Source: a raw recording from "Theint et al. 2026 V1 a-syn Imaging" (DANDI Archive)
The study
Thy1-jRGECO1a mice were injected in primary visual cortex (V1) with alpha-synuclein pre-formed fibrils, which seed aggregates, or a control solution, then imaged awake through a cranial window over months. The authors ask how cortical alpha-synuclein pathology affects spontaneous and visually evoked neuronal activity.

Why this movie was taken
It is one of many recordings, not chosen for what it shows, and may be uneventful. Head-fixed mouse 307, 4 months after injection (fibrils or control not stated), upper layers of V1, 200 µm deep. jRGECO1a brightens in neurons and their processes when they fire; it does not report aggregates. Left: fluorescence, fixed contrast. Right: same field, dF/F against each pixel's 30th percentile in this clip, black 0% to white +67%, smoothed, dim pixels damped; faint flickering grain is photon noise. By protocol, gratings in one of 8 directions were shown to the opposite eye for 1 s, with 3 s of gray screen between; onset times and directions are not in the file. Excerpt of 59.6 s, 150 frames, each averaging 4 raw frames (10 Hz), so about 0.4 s apart. Pixels 1.1 µm. Rigidly aligned; motion in depth and bleaching uncorrected.

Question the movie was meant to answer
Which neurons or processes in this field change in fluorescence during grating presentation, when, and where?

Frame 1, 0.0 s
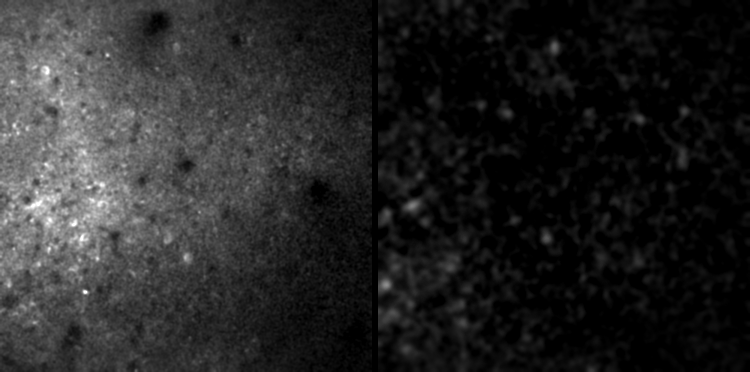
The layer 2/3 network of this awake mouse's V1 is mostly quiet as the clip opens, with only scattered, weak calcium elevations. The dF/F map shows a few dim, soma-sized or smaller spots, the clearest near the edge of the brightly labelled neuropil, and no coordinated rise across the field. A single frame cannot tell a decaying transient from noise, or gray screen from grating.

Thy1-driven jRGECO1a mainly labels pyramidal neurons [PMC6181368]. Some somata appear as small rings because the indicator fills the cytoplasm and is largely excluded from the nucleus; the haze between them is dendrites and axons. The bright puncta could be processes or indicator that has collected in lysosomes, which is known in these mice [PMC6181368]; any such lysosomal signal would not report firing. The larger dark gaps are probably vessels running through the plane, and the smaller ones unlabelled cells or capillaries. The dim side of the field probably reflects weaker expression or optical access, so silence there is weak evidence.

Normally, thalamic and recurrent excitation drives orientation-tuned neurons to spike, calcium enters, and jRGECO1a brightens within a few hundred milliseconds, then decays with a half-time near 0.4 s in V1 [PMC4846379]. Each grating should therefore recruit a sparse, direction-dependent subset, on top of activity linked to arousal and movement. Seeded alpha-synuclein could alter this balance, but the treatment is unstated and aggregates are invisible here.

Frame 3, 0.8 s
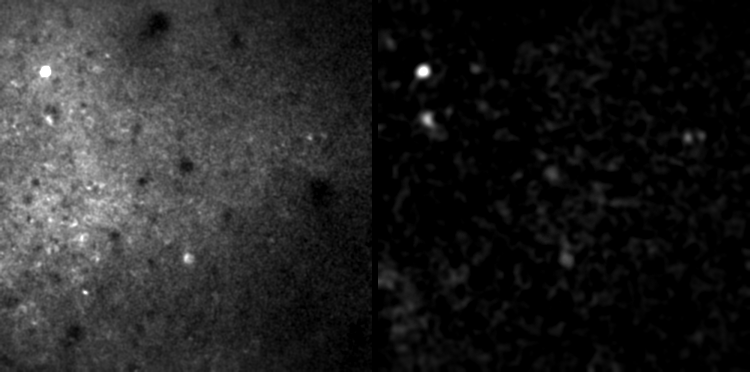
Two neighbouring neurons in the brightly labelled region have begun firing, while most of the network stays quiet. The first, a ring-shaped soma at the opening, brightens sharply by 0.4 s and more by 0.8 s, when it looks like a solid disc, at least partly because the signal saturates the display. Continued rise over two samples suggests a burst of spikes, with calcium entering faster than the cell clears it. The second, beside a small dark gap, is barely raised at 0.4 s and clear by 0.8 s, so it was recruited later or more weakly.

A soma farther down and a couple of small spots on the dim side rise only weakly, though across both samples, so that side is not wholly silent. The surrounding neuropil shows no matching rise, which argues against a broad arousal wave or bulk brightness shift. Such sparse recruitment would suit a grating that few cells prefer, but spontaneous firing fits equally well without onset times.

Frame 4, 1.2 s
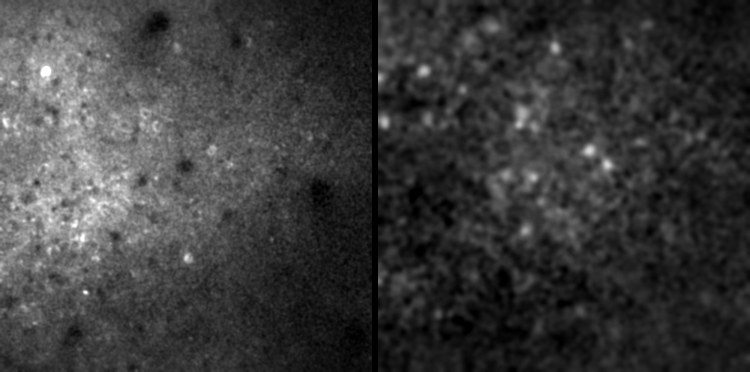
The network has switched within 0.4 s from isolated firing to a distributed response. Many separate neurons brighten together, including a close pair near the middle of the field, a cluster of ring-shaped somata beside the brightly labelled region, and others toward the upper edge. This time the surrounding neuropil rises too, by about 10–18% across the middle and upper field and about half as much low in the bright region, so local dendrites and axons probably carry shared excitatory input while a subset of cells reaches spiking threshold. The dim lower corner rises as well, although the damped map understates it.

The two early cells are out of step: the first has dimmed and the second has nearly returned to baseline. Their firing was therefore probably spontaneous rather than the start of this response.

Abrupt, patchy recruitment with neuropil is what a grating onset should produce, but an arousal or movement event could look similar. A small depth shift could also bring somata into focus and exaggerate the early cells' fast fall; the next frames' decay should help separate these.

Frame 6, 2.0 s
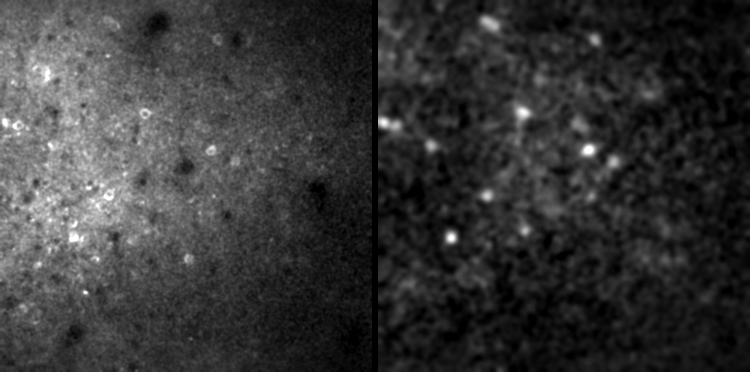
Strong activity in a few neurons now stands out from the shared rise, which is only beginning to wane. By 1.6 s the neuropil has partly faded in the middle of the field, yet across the field it keeps about three quarters of its peak at 2.0 s, so the network is still being driven. One cell of the central pair and another at the field's outer edge become the brightest sources by 1.6 s. Both are still bright at 2.0 s, so they probably keep spiking rather than just decaying from one burst. The central cell's partner fades by 1.6 s and is only weakly present again at 2.0 s. From the cluster beside the bright neuropil, a single soma emerges, with a faint tail that may be its dendrite.

By 2.0 s several other ring-shaped somata appear. Staggered recruitment could reflect a grating's sustained drive, recurrent input or arousal. However, many rings sharpen at once and the fine texture of the neuropil changes with them, so a small tissue movement may have brought some into focus, although the large vessels keep their contrast.

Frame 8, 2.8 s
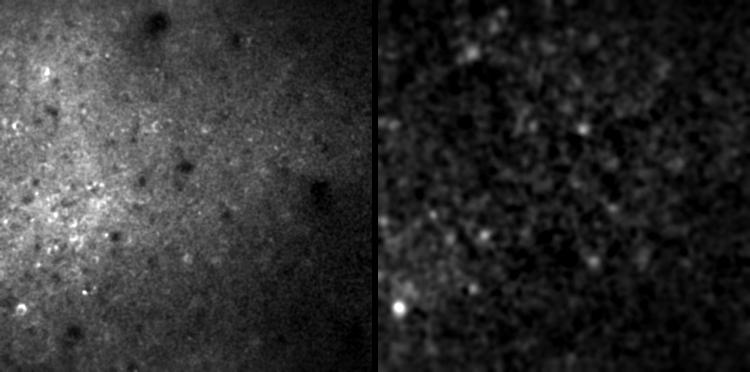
The distributed response is waning in steps, and activity is passing to a few different neurons. By 2.4 s the shared neuropil rise has fallen below half its peak, and it holds near there at 2.8 s, slightly stronger low in the bright region, so input is reduced rather than gone. The bright central cell has almost disappeared, while a soma in the brightly labelled neuropil stays strong and the active cells at the field's outer edge are still raised. By 2.8 s these have faded too. A different soma, low in the bright region and only faintly raised at 2.4 s, is now the strongest source, so it probably fired as the others fell quiet.

The shared rise stays near its peak for about a second before dropping, which would fit a 1 s grating ending followed by residual calcium, but without onset times an arousal event remains possible. The central cell loses about 70% of its rise within 0.4 s, somewhat faster than the roughly 0.4 s half-decay reported for jRGECO1a in V1 [PMC4846379]. Several rings fade and the surrounding puncta change with it, so tissue movement may contribute, which leaves the new cell's onset uncertain.

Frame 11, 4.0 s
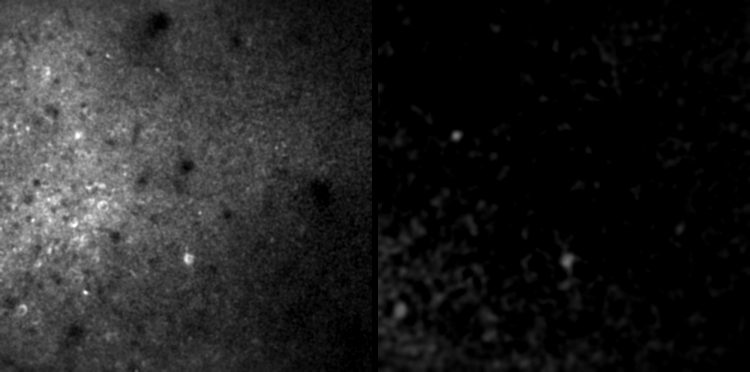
The network has returned to sparse firing by individual cells while the shared neuropil signal, still partly raised at 3.2 s, sinks to baseline or below across most of the field by 4.0 s. At 3.2 s a soma in the brightly labelled region flares, probably with a spike burst, and is much weaker by 3.6 s. By 4.0 s a soma below that region has brightened sharply back to the level it held at 0.4–1.2 s, with faint extensions that may be dendrites. A smaller cell in the upper bright region rises at 3.6 s and stays raised. Both stand out while their surroundings darken, which favours real calcium entry. If the response at 1.2 s was a grating onset, these would be spontaneous events during gray screen.

The low soma I reported as newly firing at 2.8 s halves its rise by 3.2 s, which the indicator's decay allows, and its recovery at 3.6 s suggests a second burst. It then loses almost all of that rise within 0.4 s, faster than the reported half-decay near 0.4 s [PMC4846379], so tissue movement may shape that last fall. The broad darkening could likewise combine withdrawal of shared input with a shift in depth; it is not proof of inhibition.

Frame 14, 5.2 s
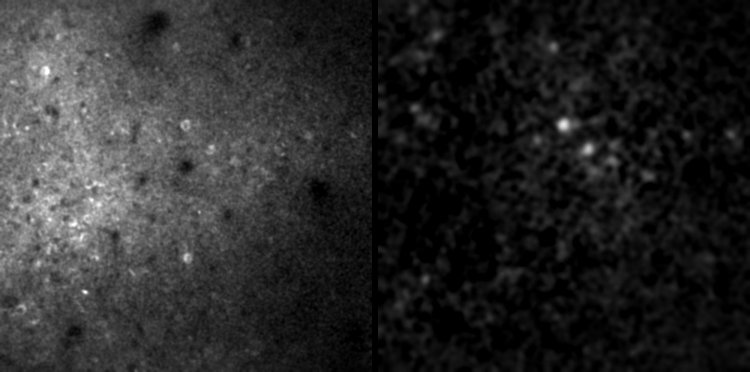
Activity has moved from the bright neuropil to a small group of neurons near the middle of the field. Two of these somata are raised by 4.4 s and stronger by 4.8 s. The upper, ring-shaped one stays bright at 5.2 s, so its calcium is probably sustained by continued spiking. The other is nearly back to baseline by then, while a separate soma between them lights up: the central cell that led the response at 1.2–2.0 s. This staggered, local recruitment suggests shared or recurrent excitation; faintly raised neuropil around them fits.

Timing does not settle the trigger. The first pair appears about 3.2 s after the 1.2 s response, early for a 4 s grating cycle, so both are unlikely to be grating onsets. The 5.2 s recruitment fits that cycle better, but one interval is weak evidence.

The two somata I favoured as real calcium events at 4.0 s dim only partly by 4.4 s. The one below the bright region stays well above its level at 3.2–3.6 s, which supports a real rise, although tissue movement may have shaped its abrupt start.

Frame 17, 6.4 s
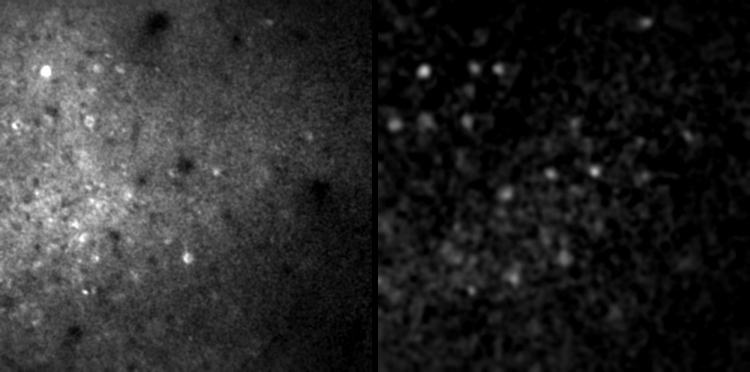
A second distributed response recruits the network, and it outlasts its shared component in individual neurons. By 5.6 s neuropil rises across nearly the whole field, and a tight cluster of somata in the bright region lights up. By 6.0 s other cells join, including an upper pair and a soma at the edge of that region. By 6.4 s most neuropil has fallen, but the pair and several others remain raised, while a bright upper soma has become strong. Shared input has probably waned while somatic calcium clears slowly or some cells keep spiking.

The neuropil onsets are 4.0–4.8 s apart given the sampling, compatible with the grating cycle, though arousal remains possible. The 5.2 s cells preceded this rise, so I was probably wrong to favour them as grating-timed. The ring I credited with sustained spiking disappears by 5.6 s, outline included, suggesting depth movement, which may also inflate the unusually uniform neuropil rise.

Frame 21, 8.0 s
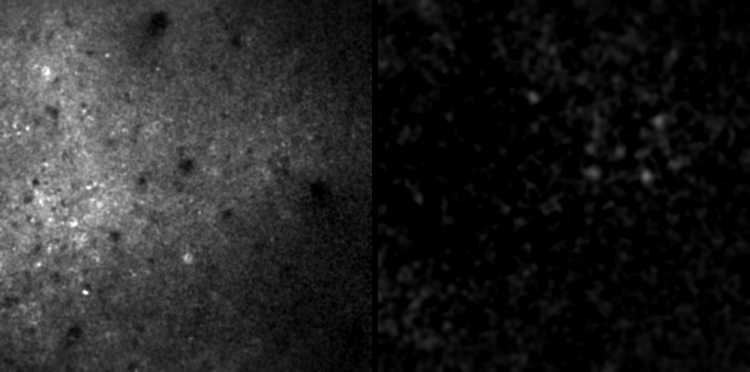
The second distributed response has ended, and firing passed briefly to other cells before the network fell nearly silent. The bright upper soma is still strong at 6.8 s while its neighbouring pair fades. It declines through 7.2 and 7.6 s, leaving a dim ring. A soma low in the field also dims over the same samples while staying visible, so calcium clearance probably explains most of both declines.

Meanwhile, the central neuron that was bright at 1.2–2.0 s and again at 5.2–6.0 s is recruited once more by 7.2 s, and one farther toward the dim side strengthens by 7.6 s, as the faint neuropil signal in the upper middle wanes. If the 5.6 s rise followed a grating onset, the central cell's return fell during gray screen, either spontaneously or as a delayed or offset response. Its earlier bouts accompanied shared rises, so it fires both with and apart from them.

By 8.0 s both have almost gone. The central cell loses about 70% of its rise within 0.4 s, as it did at 2.4 s, so fast clearance explains this collapse about as well as movement in depth, and the lull is probably real.

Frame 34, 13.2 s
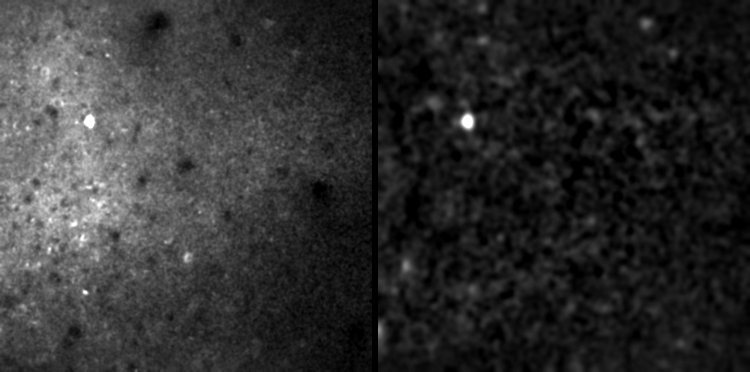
A third distributed response has passed through the network, and by 13.2 s one neuron fires strongly as a fourth begins. At 8.8 s only a few cells low in the field are active, two of them strongly at the outer edge of the bright region. Neuropil rises broadly from 9.2 s and peaks at 9.6 s as scattered somata join. By 10.4 s the neuropil signal is patchier while more ring-shaped somata stand out; both have largely faded by 11.6 s, leaving only a small close pair toward the dim side at 12.4 s.

Neuropil onsets near 1.2, 5.6, 9.2 and 13.2 s strengthen the match to the 4 s grating cycle, although the trigger remains unrecorded.

The neuron now filled with calcium was also active from 9.2 to 10.4 s, strongest at 10.0 s with a close neighbour, and was then lost. It has been re-recruited with a stronger burst, already saturating at 12.8 s, a sample before the neuropil rises about 6% across most of the field. It therefore leads this shared rise or fired spontaneously just before it. Tissue movement may have sharpened some rings, but a shift alone poorly explains this isolated, saturating rise.

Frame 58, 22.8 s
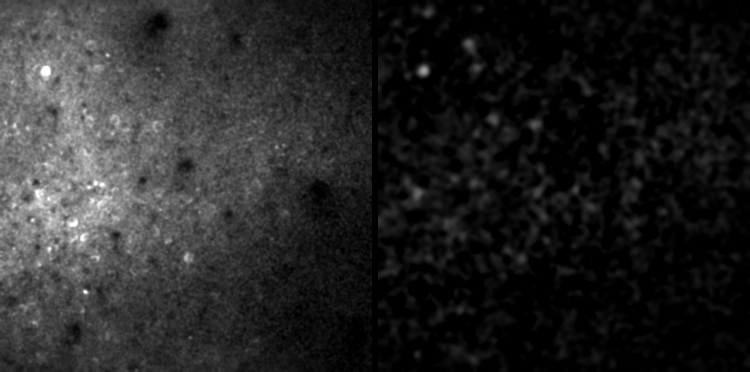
The network has passed through three more distributed responses and is quiet again, apart from a few weakly raised cells. The first peaks at 13.6 s, when neuropil rises 11–20% in every part of the field and the neuron that fired at 12.8–13.2 s stays bright into 14.0 s; a soma low at the outer edge is strongest at 14.0–14.4 s. After a near-silent lull the second arrives abruptly at 17.6 s, with even neuropil but few strongly active somata.

Near-silence at 18.8–19.2 s gives way by 20.0 s to a neuron below the bright neuropil, which stays strong through 22.0 s. Its persistence suggests sustained spiking. By 20.8 s neuropil is rising and several somata in the bright region flare, one with a short attached process, probably a dendrite. By 21.6–22.0 s a close pair there and the 13.2 s neuron take over, then shared input fades to little by 22.8 s.

These responses keep to the 4 s cycle within about 0.4 s, which favours gratings; the lower neuron, 0.8 s ahead of the last, was probably firing spontaneously. One bright-region soma dims at 21.6–22.0 s and recovers at 22.4 s, which could be renewed firing or refocusing, and the same is true of the upper soma raised at 20.0 and 22.4 s.

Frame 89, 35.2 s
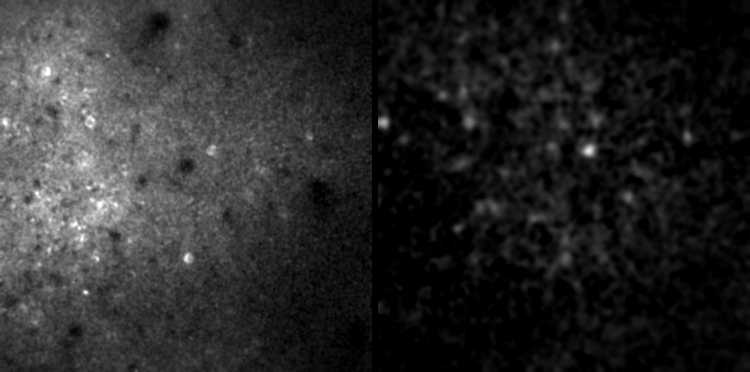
The network has passed through three further distributed responses, and as the last fades one mid-field neuron fires late. Neuropil rises at 25.6–26.0 s, 29.6–30.0 s and near 33.6 s, each after a quiet spell, so every projected onset of the 4 s cycle has been met, which strengthens the grating interpretation without proving it. The neuron below the bright neuropil again fires on its own, strongly at 27.2–28.0 s, and also at 30.4–30.8 s as a shared rise dies away, alongside a cell toward the dim side.

The third rise builds slowly from a faint start at 32.8 s, and recruitment within it is staggered. One soma in the upper bright region peaks at 33.2 s. Its neighbour, the neuron that saturated at 13.2 s, peaks at 33.6 s; it had also been strongly active at 31.2 s, before the neuropil rose, so it fires both apart from and during shared responses. A third cell at the field's edge is strongest at 34.4 s.

The mid-field neuron, the same central cell seen at 1.2–2.0 and 7.2 s, appears at 34.8 s and strengthens by 35.2 s. That is probably too late for a grating onset; it may be firing spontaneously or in an offset response. Its ring also emerges in the fluorescence image, so movement into focus could contribute.

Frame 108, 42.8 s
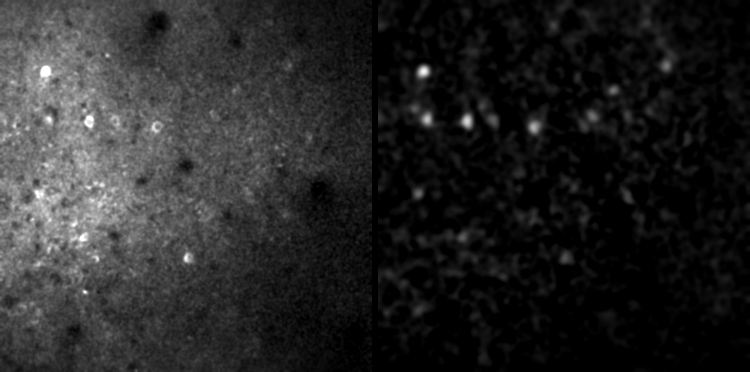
Two more shared responses have swept the network, and the second has narrowed to a few strongly active neurons. Two neighbouring somata of the upper bright region, the pair seen at 33.2–33.6 s, fire strongly together at 36.8 s, ahead of the first neuropil rise at 37.6–38.0 s. After a sparse lull at 40.4–40.8 s, one of them, the ring-shaped soma of 13.2 s, lights up by 41.2 s as neuropil begins to rise, peaking at 41.6 s. Both somata stay bright through 42.8 s, after the neuropil has faded, so their calcium probably reflects continued spiking or slow clearance. By 42.8 s an upper soma saturates the display and another ring joins, suggesting staggered recruitment. Both rises lie within about 0.4 s of the projected 4 s cycle, again favouring gratings.

A different mid-field neuron, strongly active at 38.8–39.2 s, probably fired during gray screen. It fades at 40.0–40.4 s, when the 35.2 s neuron weakly reappears, then returns as that cell disappears. Fine structure across the field shifts slightly over 39.2–40.4 s, so tissue movement may explain this alternation, which weakens my offset-response interpretation at 35.2 s.

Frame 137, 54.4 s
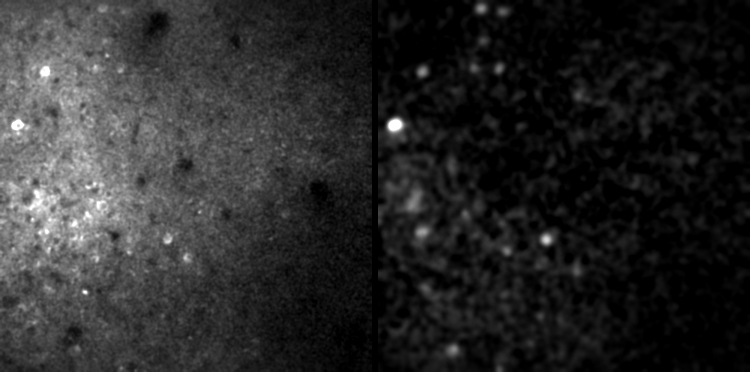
Three more shared responses have swept the network, and by 54.4 s the last has narrowed to a few strongly active neurons. Neuropil rises at 45.6 s and 49.6 s, both on the projected 4 s cycle. A smaller off-cycle rise at 47.6–48.0 s comes with a strong cell toward the dim side and then one low in the bright region, so brief shared activity can also arise between gratings.

Before the last response, firing was sparse: a neuron near a dark gap on the dim side is active at 50.8–51.2 s and gone by 52.0 s. Neuropil then climbs slowly from 52.4–52.8 s to a weak peak at 53.6 s, about 10% in the lower field but only 3–4% across the upper field. It then retreats toward the bright region, suggesting shared drive is waning.

A ring-shaped soma at the field's outer edge brightens over three samples and saturates the display at 54.4 s, probably from a sustained burst. A neuron below the bright region peaks at 52.0 s, is lost by 52.8 s and flares again at 54.0 s, so it probably fires both spontaneously and with the shared response. Its neighbour stays visible throughout, which favours real calcium entry over depth movement. Upper cells instead swap between 51.2 and 52.0 s, where refocusing remains likely.

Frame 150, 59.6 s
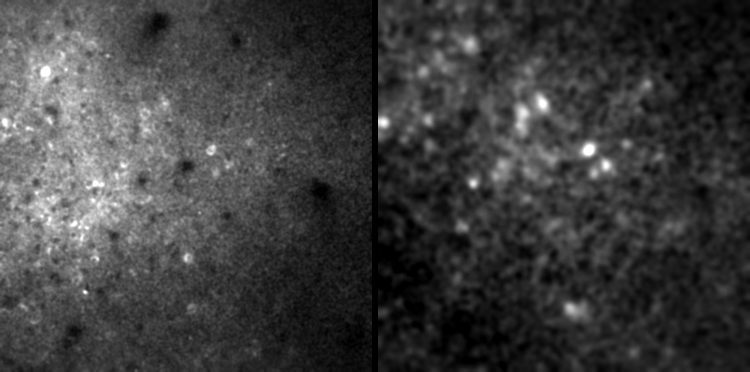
The network produces two strong shared responses here, and the second does not fit the grating cycle. The edge neuron that saturated at 54.4 s is nearly at baseline by 55.2 s, and firing passes briefly to two mid-field cells, then by 56.0 s to a close group toward the dim side. At 57.6 s, on the projected cycle, neuropil jumps by 13–18% throughout the field and scattered somata join; it is already waning at 58.0 s. The field then falls below its usual baseline at 58.4–58.8 s, yet by 59.6 s neuropil rises almost as strongly.

This last rise, already under way at 59.2 s, comes about 2 s before the next projected onset, so arousal, movement or spontaneous recurrent activity probably drives it. Every projected onset has been met, so cycle timing remains useful, but it cannot identify a grating alone.

The active pattern resembles that of 1.2 s more than any later response: the same central pair and outer-edge soma light up. The network may be re-entering the same ensemble. However, the fine texture of the field also resembles the earlier one and two vessels stand out more sharply, so a similar focal position may favour these cells. The rise spares the lower bright neuropil, so a uniform brightness shift is unlikely.

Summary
In this awake V1 layer 2/3 network, sparse firing by individual neurons is punctuated by brief shared responses. Shared thalamic and recurrent input probably raises calcium in dendrites and axons, while a changing subset of somata spikes. The field is mostly quiet at 0 s. Neuropil and scattered somata rise together at 1.2 s; neuropil falls below half its peak by 2.4 s and reaches baseline by 4.0 s.

This repeats on all 15 cycles, every 4 s within about 0.4 s, from 1.2 s to 57.6 s. Individual cells, such as those at 6.4 s, outlast the shared rise.

A black-screen recording of the same mouse a month later lacks this 4 s rhythm, which supports gratings as its cause. The strong rise at 59.2–59.6 s is the clear exception, probably from arousal, movement or spontaneous activity; a smaller one occurs at 47.6–48.0 s. Neurons also fire between responses, as at 27.2 and 36.8 s. Small tissue movements distort some onsets and losses.

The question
Partly. Neuropil across the field probably responds to gratings, by about 10% of local fluorescence on average. Its emphasis shifts: middle and upper field at 1.2 s, lower field at 13.6 and 53.6 s. The most cycle-bound soma is the outer-edge ring that saturates at 54.4 s: it is active on about 10 of 15 cycles, and not clearly between them. A soma in the upper bright region is nearly as faithful, on about half the cycles. The kymograph neuron, a ring beside the bright neuropil, also follows the cycle (strongest near 10, 13–14, 22 and 41–42 s) but fires off it near 31 and 36–37 s.

Screen light leak is unlikely to explain the rises, which scale with local fluorescence and are smaller inside vessels. Without onset times, stimulus-locked movement remains possible. Direction tuning, and any effect of alpha-synuclein, cannot be judged.

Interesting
1. Shared neuropil rises recur on every cycle with similar size (peaks vary by about a quarter of their mean), while single-cell peaks typically vary by about their whole mean. In other V1 recordings, neuropil was likewise more reliable than nearby somata [PMC5519560]. Population input may be reliable while spiking depends on direction or brain state. I am confident of the pattern, not its cause. Test: align neuropil-subtracted traces to the stimulus log and compare repeats of one direction.

2. The response at 59.6 s resembles the one at 1.2 s, lighting the same central pair, although only the first fits the cycle. The brighter cell of that pair also fires at 5.2–6.0, 7.2–7.6 and 34.8–35.6 s, with no consistent place in the cycle, so an offset response is not supported. A recurring ensemble or a recurring focal position could explain it; confidence is low. Test: volumetric imaging, with the stimulus log.

3. The kymograph neuron fires more often, on and off cycle, from about 29.6 to 46 s, then falls mostly quiet. This could reflect arousal, changed excitability or slow focus drift; confidence is low. Test: record pupil and running with depth correction, then compare fibril-injected and control mice.

